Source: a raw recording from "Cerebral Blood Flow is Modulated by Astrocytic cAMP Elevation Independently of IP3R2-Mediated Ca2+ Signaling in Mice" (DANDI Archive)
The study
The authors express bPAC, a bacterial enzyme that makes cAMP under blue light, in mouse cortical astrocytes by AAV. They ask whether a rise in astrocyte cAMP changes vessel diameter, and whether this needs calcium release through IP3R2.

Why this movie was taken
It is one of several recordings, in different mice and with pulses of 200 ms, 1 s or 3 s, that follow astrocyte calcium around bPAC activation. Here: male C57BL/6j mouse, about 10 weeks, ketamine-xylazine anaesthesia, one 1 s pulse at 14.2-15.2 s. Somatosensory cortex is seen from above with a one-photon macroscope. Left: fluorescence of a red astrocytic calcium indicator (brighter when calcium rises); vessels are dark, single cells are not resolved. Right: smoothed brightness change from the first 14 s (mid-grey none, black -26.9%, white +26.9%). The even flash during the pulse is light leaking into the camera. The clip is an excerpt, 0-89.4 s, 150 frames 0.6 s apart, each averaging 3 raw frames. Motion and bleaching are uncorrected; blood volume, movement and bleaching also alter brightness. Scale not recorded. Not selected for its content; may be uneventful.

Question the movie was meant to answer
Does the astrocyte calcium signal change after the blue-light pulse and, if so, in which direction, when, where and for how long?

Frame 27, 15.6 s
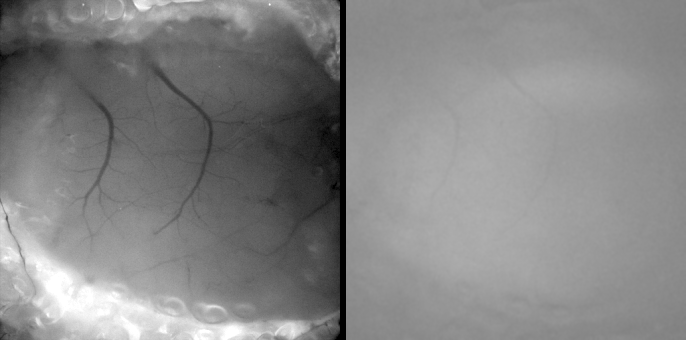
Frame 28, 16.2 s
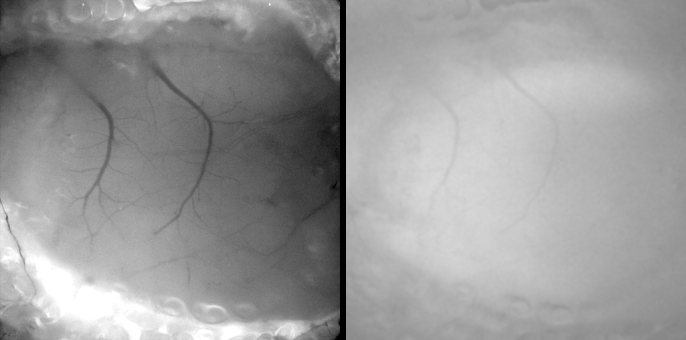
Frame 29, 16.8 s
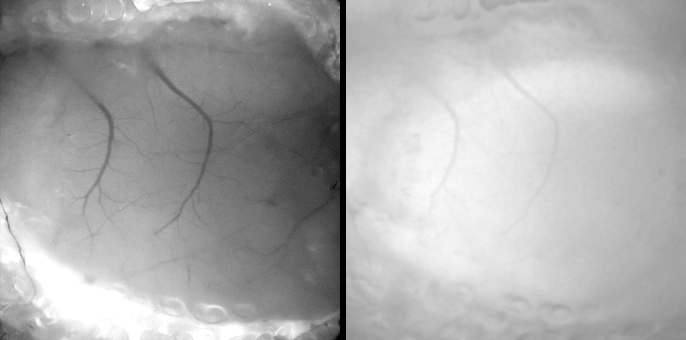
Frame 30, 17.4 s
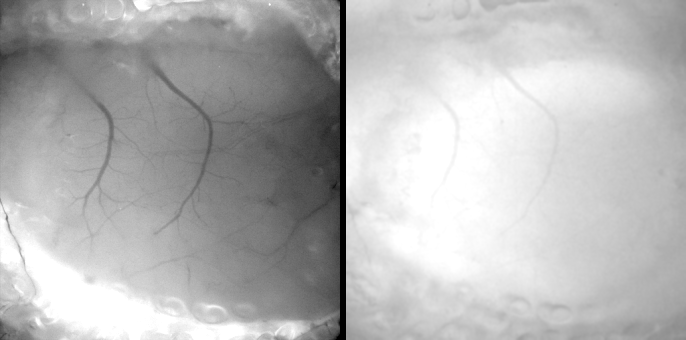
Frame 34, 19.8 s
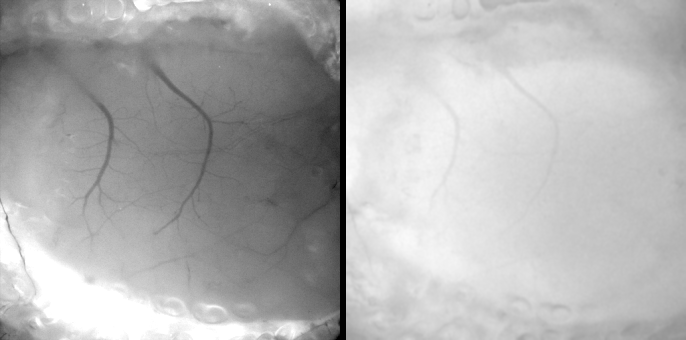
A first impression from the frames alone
Astrocyte calcium grows in the dark, peaks about 3 s after the pulse and ends early relative to the expected cAMP lifetime. The frames show the signal growing after the light is off (15.6 to 17.4 s) and peaking near 18 s. It halves within about 4 s of the peak and falls roughly exponentially with no plateau. In neurons, cAMP made by bPAC takes about 10 s to halve (PMC8522238). If astrocyte cAMP lasts similarly, calcium adapts to cAMP rather than following it. Possible causes are IP3R2 desensitisation, store depletion, or a target that senses the rate of cAMP change. Astrocyte phosphodiesterases could instead clear cAMP faster than neurons do, which would remove the mismatch. cAMP is not measured here.

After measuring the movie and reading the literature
Astrocyte calcium rises briefly after blue light
In all six recordings, from three mice by vessel pattern, the red astrocyte calcium signal fell to half within 2.8-5.0 s of its peak after a blue flash, but a weak remainder often lasted tens of seconds, and because cAMP was not measured nothing here shows that calcium ends before cAMP does.

What cannot be tested comes first. cAMP was not recorded, and no bPAC-free or IP3R2-deficient mouse and no paired pulses were available. The cause of the signal and the proposed adaptation are therefore inference.

What is seen: after a 1 s blue flash the astrocyte calcium signal across this cortex is only 31% of its peak in the first dark frame, climbs to 23% by 3.1 s after the light, and halves 4.2 s later. Noise is 0.14%, sampled shift at most 0.12 px. The signal is largest around the smaller trunk (28%) and weaker on the right (16%), with half-decays of 3.75-4.33 s in five regions.

The early fall is found in 6 of 6 recordings from three animals, 2.8-5.0 s. Large growth after a timed light-off is found in 3 of 6, all from this one animal. In a second animal 88% of the peak is reached by the first dark frame; in the third it depends on an assumed pulse time in one recording and is not seen in the other. The lack of a plateau does not generalise: two phases are clear in 3 of 6 recordings (two animals), with 17-36% of the peak left after 10 s. Even here 11% remains at +20 s after slope correction, and centre minus surround keeps a flat 12-15%.

The claim that calcium ends early rests on a 10 s half-time of a channel current in cultured neurons. If astrocyte cAMP did last that long, calcium following its square would halve in 5.0 s without adaptation. That simple curve does not fit everything: the best power runs from 0.79 to 2.23 and 3-8% of the peak is unexplained at +20 s in all six. Partial adaptation, fast cAMP clearance or a mixed population could each give the rest. In cortical astrocytes under noradrenaline, calcium subsides while cAMP persists (PMC6981284), the nearest paper opened, but through separate receptors.

R-GECO1 photoswitching decays in 0.56-1.01 s and, averaged into 0.6 s frames, would fall from the first dark frame, so it does not make this transient. It is less firmly excluded in the animal with little dark growth. Blood volume and bleaching may shape the late dip. Frame averaging blurs timing by about 0.6 s; the short baseline makes the tail size uncertain; one-photon summing hides single cells.

The source paper could not be opened. Its record names calcium imaging around bPAC activation, so the transient is very probably its own result. What remains is a question, not a finding: does astrocyte calcium adapt to cAMP?

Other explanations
1. Adaptation (IP3R2 desensitisation, store depletion, rate sensing) while cAMP persists: about 0.3. For: fast phase plus low tail in 3 of 6 recordings is also what partial adaptation would look like; and in cortical astrocytes under long noradrenergic stimulation calcium peaked at 11.3 s and was back at base after 70 s while cAMP stayed up (PMC6981284). But there calcium and cAMP come from different receptors. Against: nothing here requires it.
2. Fast phosphodiesterase clearance with calcium following cAMP: not separable, part of the 0.5 above.
3. Blue-light photoswitching of the unnamed red indicator: as main cause, below 0.05 in this subject, about 0.1 in rec_16130049, where 88% of the peak is reached by the first dark frame. R-GECO1 switching decays with constants of 0.56-1.01 s (PMC3586699); averaged to 0.6 s frames it must fall from the first dark frame on (simulation), whereas the signal triples here. Even rec_16130049 decays more slowly (fast constant 2.2 s). jRGECO1a photoswitches, jRCaMP1a does not (PMC4846379).
4. Blood volume trimming the decay: about 0.2 as contributor. Late dips of -1 to -6% fit dilation or bleaching. Trunks did not clearly widen, but are only 4-5 px wide, may be veins, and capillaries are unmeasured.
5. Arousal by the light: about 0.05. Awake control mice showed LED-evoked dilation (PMC10487464); these are anaesthetised.
6. Movement, focus or bleaching making the transient: excluded on size and timing.

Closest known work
Nearest opened: PMC6981284 (passages). Same: mouse cortical astrocytes, calcium transient, cAMP slow and lasting. Different: noradrenaline drives each through its own receptor; calcium is not driven by cAMP.
PMC8522238 (opened; passages): source of the 10 s; bPAC in neurons, channel current, 50 ms pulse; no astrocytes or calcium.
PMC10487464 (opened; passages): light-driven Gq receptor in astrocytes, strong endfoot calcium rise after a 1 s LED; Gq not cAMP.
PMC8019746 (opened; mainly Methods): 1 s Optoalpha1AR activation with RCaMP, repeatability at 3 and 9 min; Gq not cAMP.
PMC5544736 (opened; passages): bPAC with red cAMP sensor in HeLa cells, duration follows light; drugs in astrocytes.
PMC12554215 (opened; passages): red-light cyclase in cortical astrocytes, potentiation kept in IP3R2-deficient mice, hemodynamic increases; no astrocyte calcium trace in the passages read.
PMC3586699 and PMC4846379 (opened; passages): photoswitching of red indicators.
PMC5471599 (not opened, abstract): cAMP and PKA sensitise IP3 receptors.
Left as new: at most the unproved question whether the fast phase and the tail reflect adaptation to cAMP.

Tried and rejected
Right-panel means set aside for clipping. First script failed on a missing module. My earlier count of three other mice was wrong: two of those recordings share one vessel pattern, so two other animals. A single power-law readout of a 10 s cAMP decay was tried and does not fit the tails. Saturating Hill readouts with K 0.2-0.5 of peak cAMP give half-decays of 10-24 s and would not fit; K at 1-2 times the peak gives 5.3-8.0 s, still slower than the 4.2 s seen. A light-dose ordering was dropped. The 3 s movie's peak is unusable because of leak. Late dips not assigned to calcium.
Processing: averaging three raw 0.2 s frames blurs timing by up to about 0.6 s and can mix leak into the 15.0 s frame, but cannot make a 3 s dark rise or a 4 s decay. The 89 s excerpt limits the baseline to 14 s, so slope correction, and with it the size of the tail, is uncertain. One-photon depth summing and scatter mix cells and layers: a fast tissue average need not be a fast single cell, and the halo outside the window peaks later. Contrast, gamma and 8-bit steps were undone or are small; bright skull pixels that clip were left out.

